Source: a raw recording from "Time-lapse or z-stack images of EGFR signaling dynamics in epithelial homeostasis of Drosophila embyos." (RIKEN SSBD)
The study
Confocal time-lapses (Olympus FV1000) of living Drosophila embryos, from about stage 10-12 onward, made to ask how EGFR-ERK signalling and contact with the vitelline membrane bear on epithelial integrity. Other recordings include control and Egfr mutant embryos, intact or laser-wounded, and embryos with an ERK sensor.

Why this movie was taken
As a wounding test, an embryo carrying HS-GFP (read as heat-shock-inducible GFP) and histone-RFP received a local infrared laser pulse (100 mW, 0.5 s). No Egfr mutation is stated. Top: maximum projections, histone-RFP (chromatin) magenta, GFP channel green; smooth green signal and granules are probably vitelline membrane and yolk autofluorescence. Bottom: transmitted light, mean of five middle planes. View inferred dorsolateral; stage not recorded. Stacks have 31 planes 1 µm apart; 0.375 µm/pixel. There are 18 frames, every 10 min, 0-171 min. Two series were joined: 0 and 10 min are labelled "before", the second is shown from 30 min. The pulse is inferred to fall between them; exact time and position are unknown. One black frame is a missing time point. The focus range was shifted during recording; projection loses depth, and bleaching and drift are uncorrected.

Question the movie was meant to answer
What, if anything, changes in the GFP signal, nuclei and tissue after the local infrared pulse, where and when?

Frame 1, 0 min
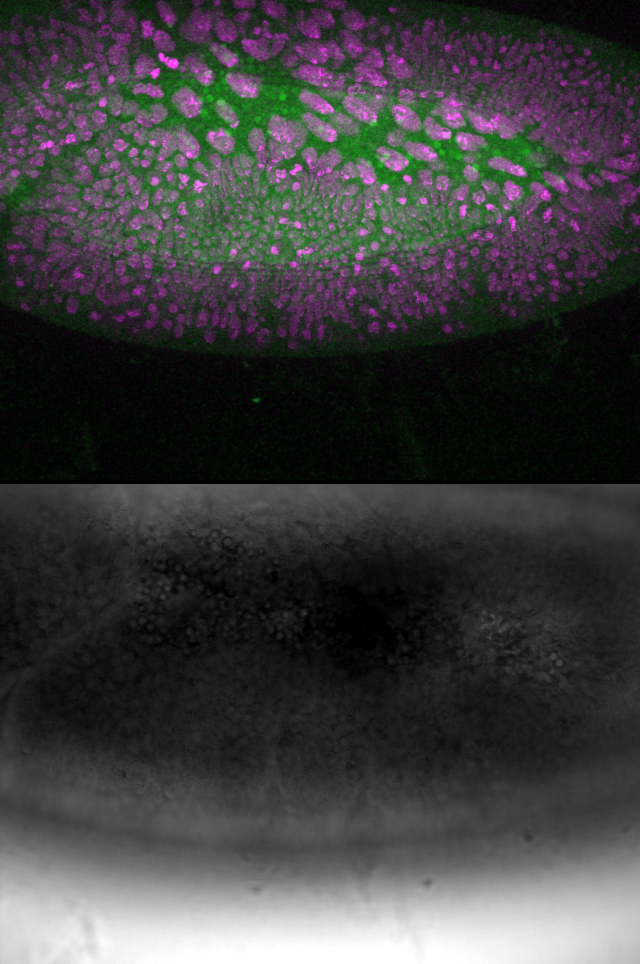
This is a living Drosophila embryo whose flank is covered by two continuous epithelia, with histone-RFP marking the chromatin of each. The large, widely spaced nuclei belong to the amnioserosa, a thin, flat, non-dividing extraembryonic sheet over the yolk, whose granules show between them. The small, crowded nuclei on either side belong mainly to the germ band, including the ectoderm that forms epidermis. This layout suggests an extended or early retracting germ band, though the stage is a guess. Scattered compact, very bright chromatin among the small nuclei probably marks mitoses, with some possibly dying cells, so the tissue is still proliferating.

The heat-shock transgene should be nearly silent at rest. In other work, heat makes heat-shock factor trimerise and bind the promoter, and GFP becomes visible only after transcription, translation and chromophore maturation, over tens of minutes or longer. Infrared light heats water locally, so a 0.5 s pulse could switch on GFP in surviving heated cells, or kill cells and wound the epithelium if too hot.

Now, before the pulse, no distinct group of cells stands out with GFP. The smooth signal over the yolk and flank is probably autofluorescence, and neither sheet shows an obvious gap, giving the baseline for later frames.

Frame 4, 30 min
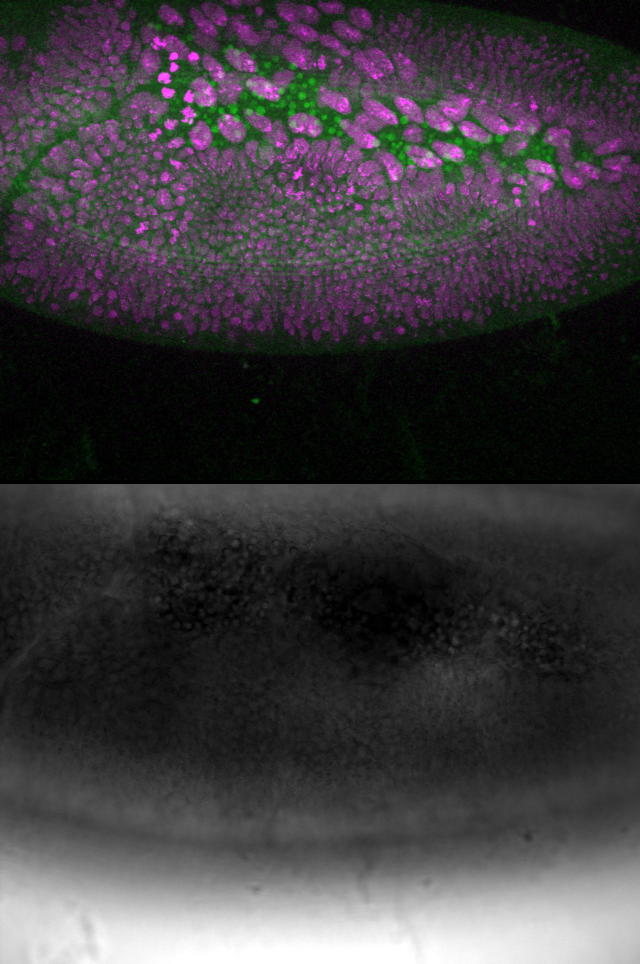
No surviving group of cells has visibly switched on HS-GFP in this first view after the inferred pulse, as expected if transcription, translation and GFP maturation still lag behind the heat. The diffuse signal over the flank is fainter and the yolk granules sharper, but this was already so at 10 min and the curved outer flank has barely dimmed, so the focus shift explains it better than bleaching.

The clearest local change is in the germ band beside the amnioserosa. About ten rounded nuclei, roughly 3 µm apart, now lie in short rows slightly set off from their neighbours, with two compact, bright nuclei at the edge and condensed figures, probably mitoses, just outside. No such array is evident at 0 or 10 min. This may be the heated site, with cells killed or arrested in place, but freshly divided cells or a natural cluster could look similar.

Elsewhere in the germ band, scattered condensed figures have become fewer, probably because a round of divisions is ending. At one end of the amnioserosa, compact bright nuclei have multiplied; this began by 10 min, so the pulse did not start it. They could be dividing or dying. The amnioserosa remains continuous.

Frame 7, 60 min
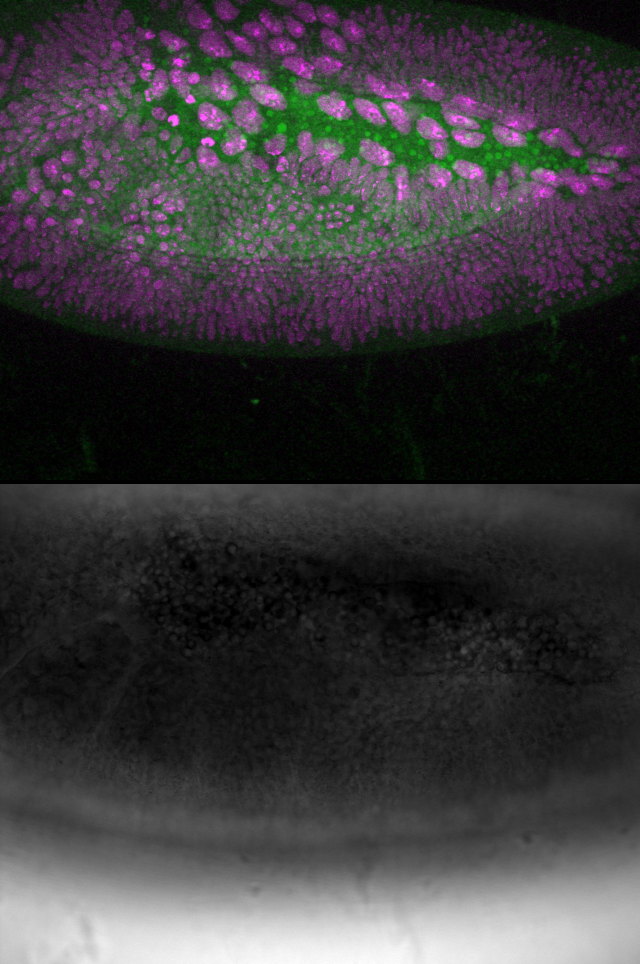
The odd germ-band patch beside the amnioserosa behaves as a block of cells that neither divides nor rearranges. The rows of about ten rounded nuclei present at 30 min keep the same arrangement at 40, 50 and 60 min, with the same compact, bright nucleus at one corner, while nuclei elsewhere in the germ band change their pattern between frames. By 60 min a nucleus-poor rim is clear, and a small dark spot has appeared beside the bright corner in transmitted light. Cells killed or arrested by heat and held in place would explain this; an arrested natural cluster remains possible. No open gap is seen.

Just outside the block, condensed figures, including a separating pair at 40 min, last through 50 and give way mostly to rounded nuclei by 60, so division continues beside it. Another germ-band group, nearer the wide end of the amnioserosa, changed in the same way.

At the end of the amnioserosa, compact bodies persist across the interval, some now crescent-shaped. That is long for individual mitoses and favours dying cells or engulfed corpses, perhaps in haemocytes.

HS-GFP induction is still not evident, since the patch matches its surroundings. The broad signal rose at 40 min, fell at 50 and rose again, which fits changing focus over autofluorescence better than accumulating GFP.

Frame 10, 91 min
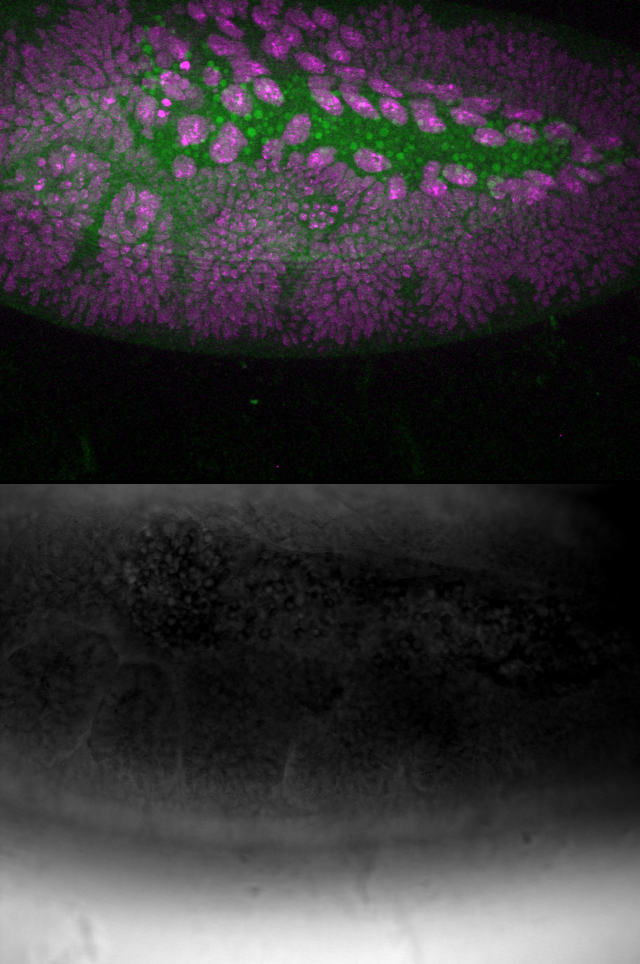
The germ band is now folding deeply at regular intervals. Nucleus-poor clefts about 40 µm apart align with furrows in transmitted light. They are deepest near the wider end of the amnioserosa, where adjoining lobes bulge, probably gnathal segments, and shallower clefts follow along the flank by 80-91 min. Faint furrows with similar spacing were already visible at 0 min, so folding is a developmental programme rather than a wound. In other work, shallow, transient parasegmental grooves form at stages 10-11, and deep folding at segment borders needs Hedgehog from stage 12 (PMC5964650).

The odd patch keeps the same rounded nuclei in the same rows, inside its nucleus-poor rim. A dark body in transmitted light spreads over it from the bright corner, from about 3.5 µm across at 70 min to about 10 µm at 91. Dead cells becoming denser would explain this; a natural cluster is possible. No open hole is visible.

The amnioserosa is opening out: the yolk strip free of large nuclei widens from about 7 to 14 µm between 60 and 91 min, perhaps as its cells spread. Compact bodies at its end dwindle to a few, through clearance or loss from the imaged depth. HS-GFP induction is still not convincing; pale patches at the amnioserosa margin were present before the pulse and are probably yolk granules overlapping nuclei.

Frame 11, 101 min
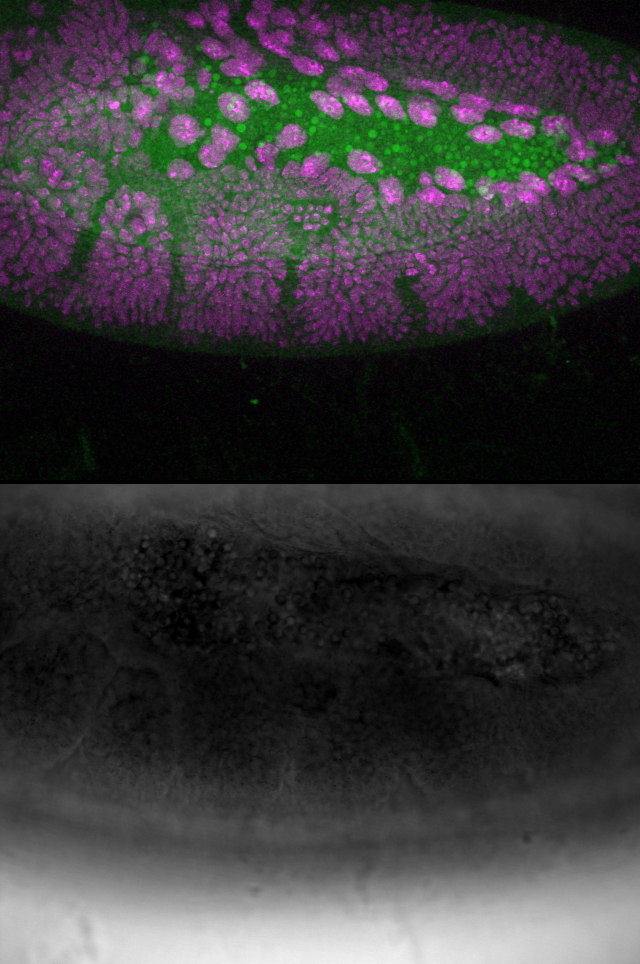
The germ band is still folding into segments. The nucleus-poor clefts farther along the flank are now more sharply cut, matched by faint furrows in transmitted light, so segmentation is proceeding at the same regular spacing on both sides of the odd patch.

That patch still holds the same ten or so bright, rounded nuclei in unchanged rows, with the nucleus-poor rim around them. The dark body in transmitted light has spread further, to about 12 µm, and now overlies most of the block. Neighbours have not closed in, which fits damaged cells set apart from the epithelium, but a natural cluster is not excluded.

Beside one of the newer clefts, a few nuclei have abruptly become compact and bright. Their sudden appearance suggests a small group entering mitosis, though dying cells could look similar.

The amnioserosa goes on opening, with the nucleus-free yolk strip now about 18 µm wide. At its end, the brightest compact bodies have faded further, consistent with clearance or loss from the imaged depth. HS-GFP is still not evident: the broad signal recovers together with the chromatin signal, after both dipped at 91 min, so this is not GFP accumulating.

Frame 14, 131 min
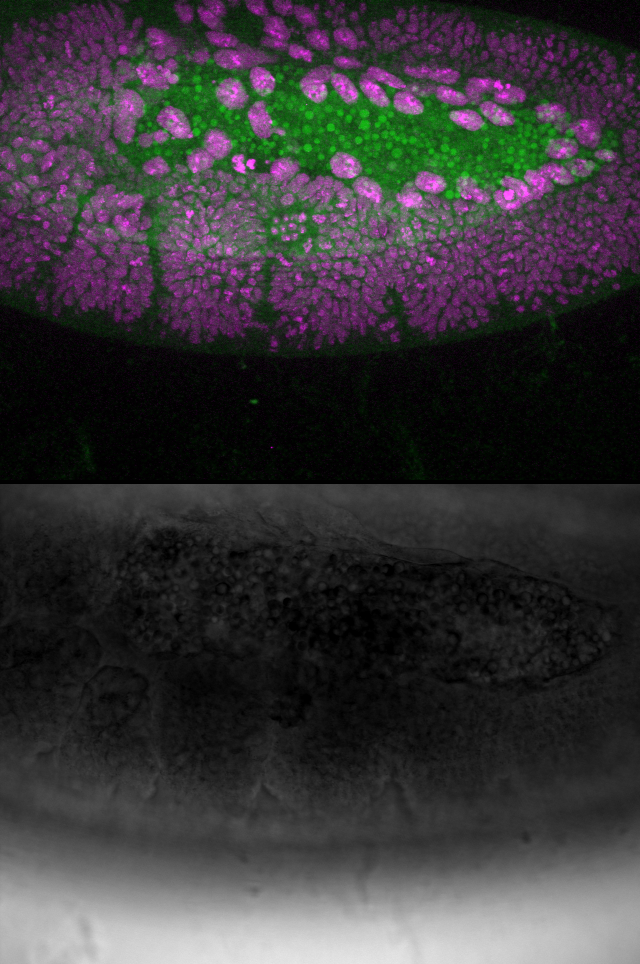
Germ-band cells are dividing in brief local groups while the segmental clefts persist. The condensed nuclei seen beside one newer cleft at 101 min were gone by 111, which favours mitosis over death. A second group then condensed beside the neighbouring cleft, peaked as a cluster at 121 and thinned by 131, as condensed nuclei appeared farther down the flank and scattered near the amnioserosa. In other work, postblastoderm cells divide in such patterned, locally synchronous domains.

At the germ-band edge of the amnioserosa, irregular chromatin first seen by 111 min has become very bright, separate clumps by 131. This suggests a dying cell fragmenting its nucleus, or a haemocyte carrying corpses. The delay gives little reason to blame the pulse. The amnioserosa has opened further, with about 25 µm of yolk now free of large nuclei.

The odd patch remains unhealed. Its nuclei have kept essentially the same rows for about 100 min, through the divisions around them, within the same nucleus-poor rim and under the dark transmitted-light body. Living epithelial cells would be expected to shift or divide, so this favours dead or arrested cells, carried along with the moving tissue. No HS-GFP-expressing group has appeared in or around it.

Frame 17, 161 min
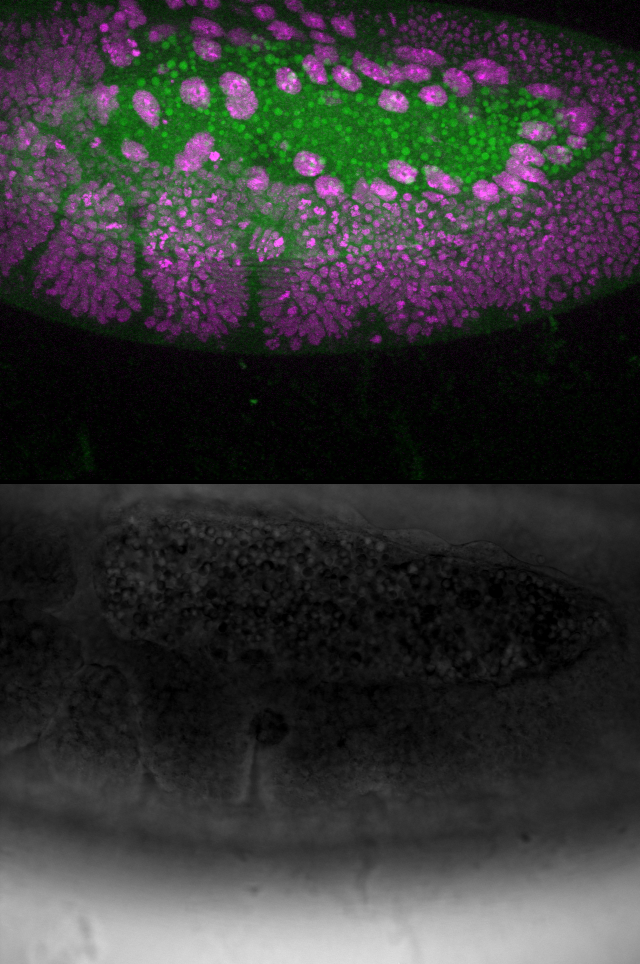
The damaged-looking patch finally loses its fixed arrangement and packs into a compact body instead of rejoining the epithelium. Its nuclei draw into a tight rosette by 141 min, and by 161 they are narrow, near-parallel strips beside an intensely bright mass, which traces back to the compact nucleus at the corner. The dark body in transmitted light stays about 12-13 µm across but becomes denser, rounder and lobed. Dead or damaged cells being squeezed into a plug would explain this, but depth is not resolved. The adjacent segmental cleft now extends up to the patch, and their sideways separation falls from about 9 to 5 µm, so an infolding placode or pit is also possible.

Germ-band division spreads beyond isolated groups. Condensed figures appear beyond the patch at 141, and by 161 many small, bright, rounded nuclei fill the flank on both sides of it, probably a mix of mitoses and new daughters, with some deaths possible.

At the amnioserosa's edge, the chromatin clumps scatter into smaller pieces and one bright body remains beside a nucleus, supporting fragmentation and clearance of a corpse. No discrete HS-GFP-expressing group is evident.

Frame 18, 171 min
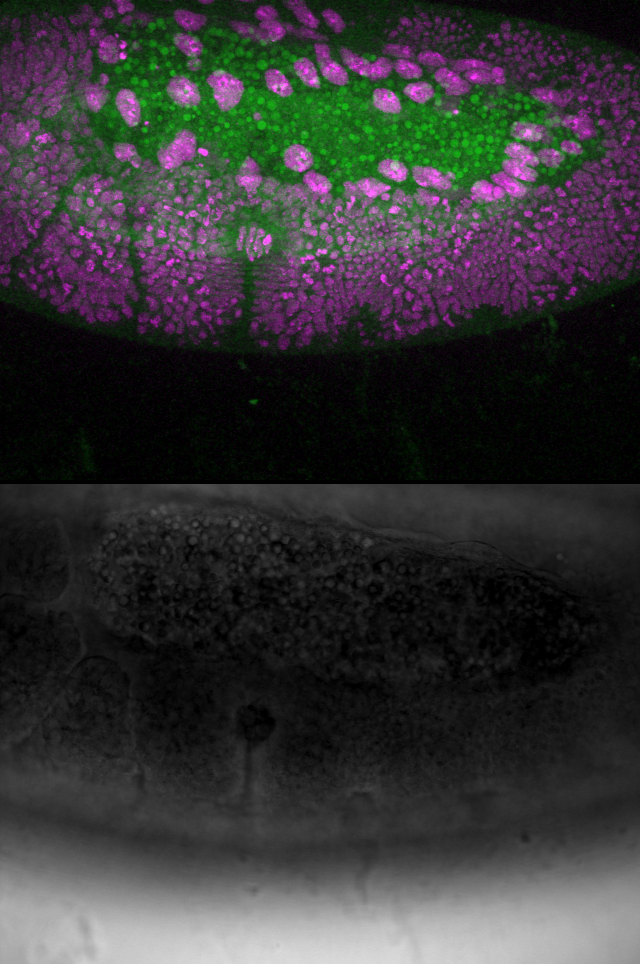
The damaged-looking patch ends the movie still set apart from the germ band. Its chromatin remains in narrow, near-parallel strips with one intensely bright mass at the edge, inside a nucleus-poor rim and under the compact dark body in transmitted light. Neither closure nor complete expulsion has occurred. Other clefts lack such a body, which weakens the pit or placode idea and favours a local lesion, though no direct evidence links it to the pulse.

Around it, proliferation moves on. Many condensed figures beside the patch give way to small, rounded nuclei, probably daughters, while condensed nuclei become common in the lobes farther from the amnioserosa. The damage therefore has not stopped nearby divisions.

The bright body beside an amnioserosa nucleus is now elongated with a smaller fragment, consistent with continuing corpse breakdown.

The apparent haze around the patch is no brighter than the signal over neighbouring tissue; it shows because nuclei are missing there. HS-GFP induction therefore remains undetected, and more than two hours after the inferred pulse, delay alone is a poor explanation. Death of the heated cells is more likely: in an infrared gene-induction test system, cells were already damaged above 13 mW (PMC13042308), although the power reaching this tissue is unknown. Insufficient heating elsewhere is possible.

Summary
The amnioserosa, a thin sheet of large-nucleated cells over the yolk, borders the germ band, whose small crowded cells divide and fold. HS-GFP should report heat-shock-factor activity in cells that survive heating. Before the inferred pulse (0-10 min), condensed chromatin was scattered through the germ band and no HS-GFP group stood out. By 30 min one small germ-band patch held about ten rounded nuclei in rows, absent at 0-10 min. These kept essentially the same arrangement until 131 min, inside a nucleus-poor rim, while other cells rearranged and divided. A dark body in transmitted light began at one corner by 50 min and covered most of the patch by about 101 min. Regular segmental clefts deepened from about 60-80 min, and the nucleus-free yolk strip widened from about 7 to 25 µm between 60 and 131 min. Condensed groups, probably mitoses, appeared beside clefts at 101 and 121 min and spread widely by 161-171 min. The patch packed into a rosette by 141 min and strips of chromatin by 161 min, still not reintegrated at 171 min. Nearby, amnioserosa-edge chromatin clumped and scattered from 111 min, suggesting a dying cell or engulfed corpses.

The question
Partly answered. The best candidate response is the germ-band patch beside the amnioserosa: first seen at 30 min, frozen in pattern to 131 min, and compact from 141 min. It was not evident at 0-10 min, and its cells neither visibly divided nor rearranged while their neighbours did, so local heat killing or arrest is probable. No open hole, full closure or complete expulsion was seen. HS-GFP induction was not detected: green signal in and around the patch stayed close to that of neighbouring tissue, and broad changes followed focus. Clefts and scattered divisions look developmental. Unknown pulse time and position, changing focus, projection and the absence of an unpulsed control prevent firm attribution, and a natural cell cluster is not excluded.

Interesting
First, the patch lies at the amnioserosa-facing end of a segmental cleft. Both travel with the tissue, and their sideways separation falls from about 13 µm at 91 min to 3 µm at 171. This suggests that the abnormal cells stay attached to moving epithelium and are drawn toward the fold; whether they distort it is a guess. Confidence is moderate for the association and low for the cause. Wounds placed on and between prospective borders, with E-cadherin and myosin reporters and sham controls, would test it.

Second, condensed nuclei appear beside successive clefts before division becomes widespread, including around the patch by 161 min. Division may follow segmental patterning, with damage perhaps adding nearby divisions. Patterned mitosis is likely; a wound effect is speculative. A cell-cycle reporter in pulsed and unpulsed embryos would separate them.

Third, the yolk strip under the amnioserosa widens mainly between 60 and 131 min, and its nuclei become somewhat rounder (median length-to-width about 1.8 at 0 min, 1.5 at 171). Amnioserosa cells may be spreading as germ-band retraction begins. Confidence is moderate for the widening and low for the nuclear shape, because drift, focus and frame-to-frame scatter contribute. Membrane-labelled, depth-resolved imaging would measure it.

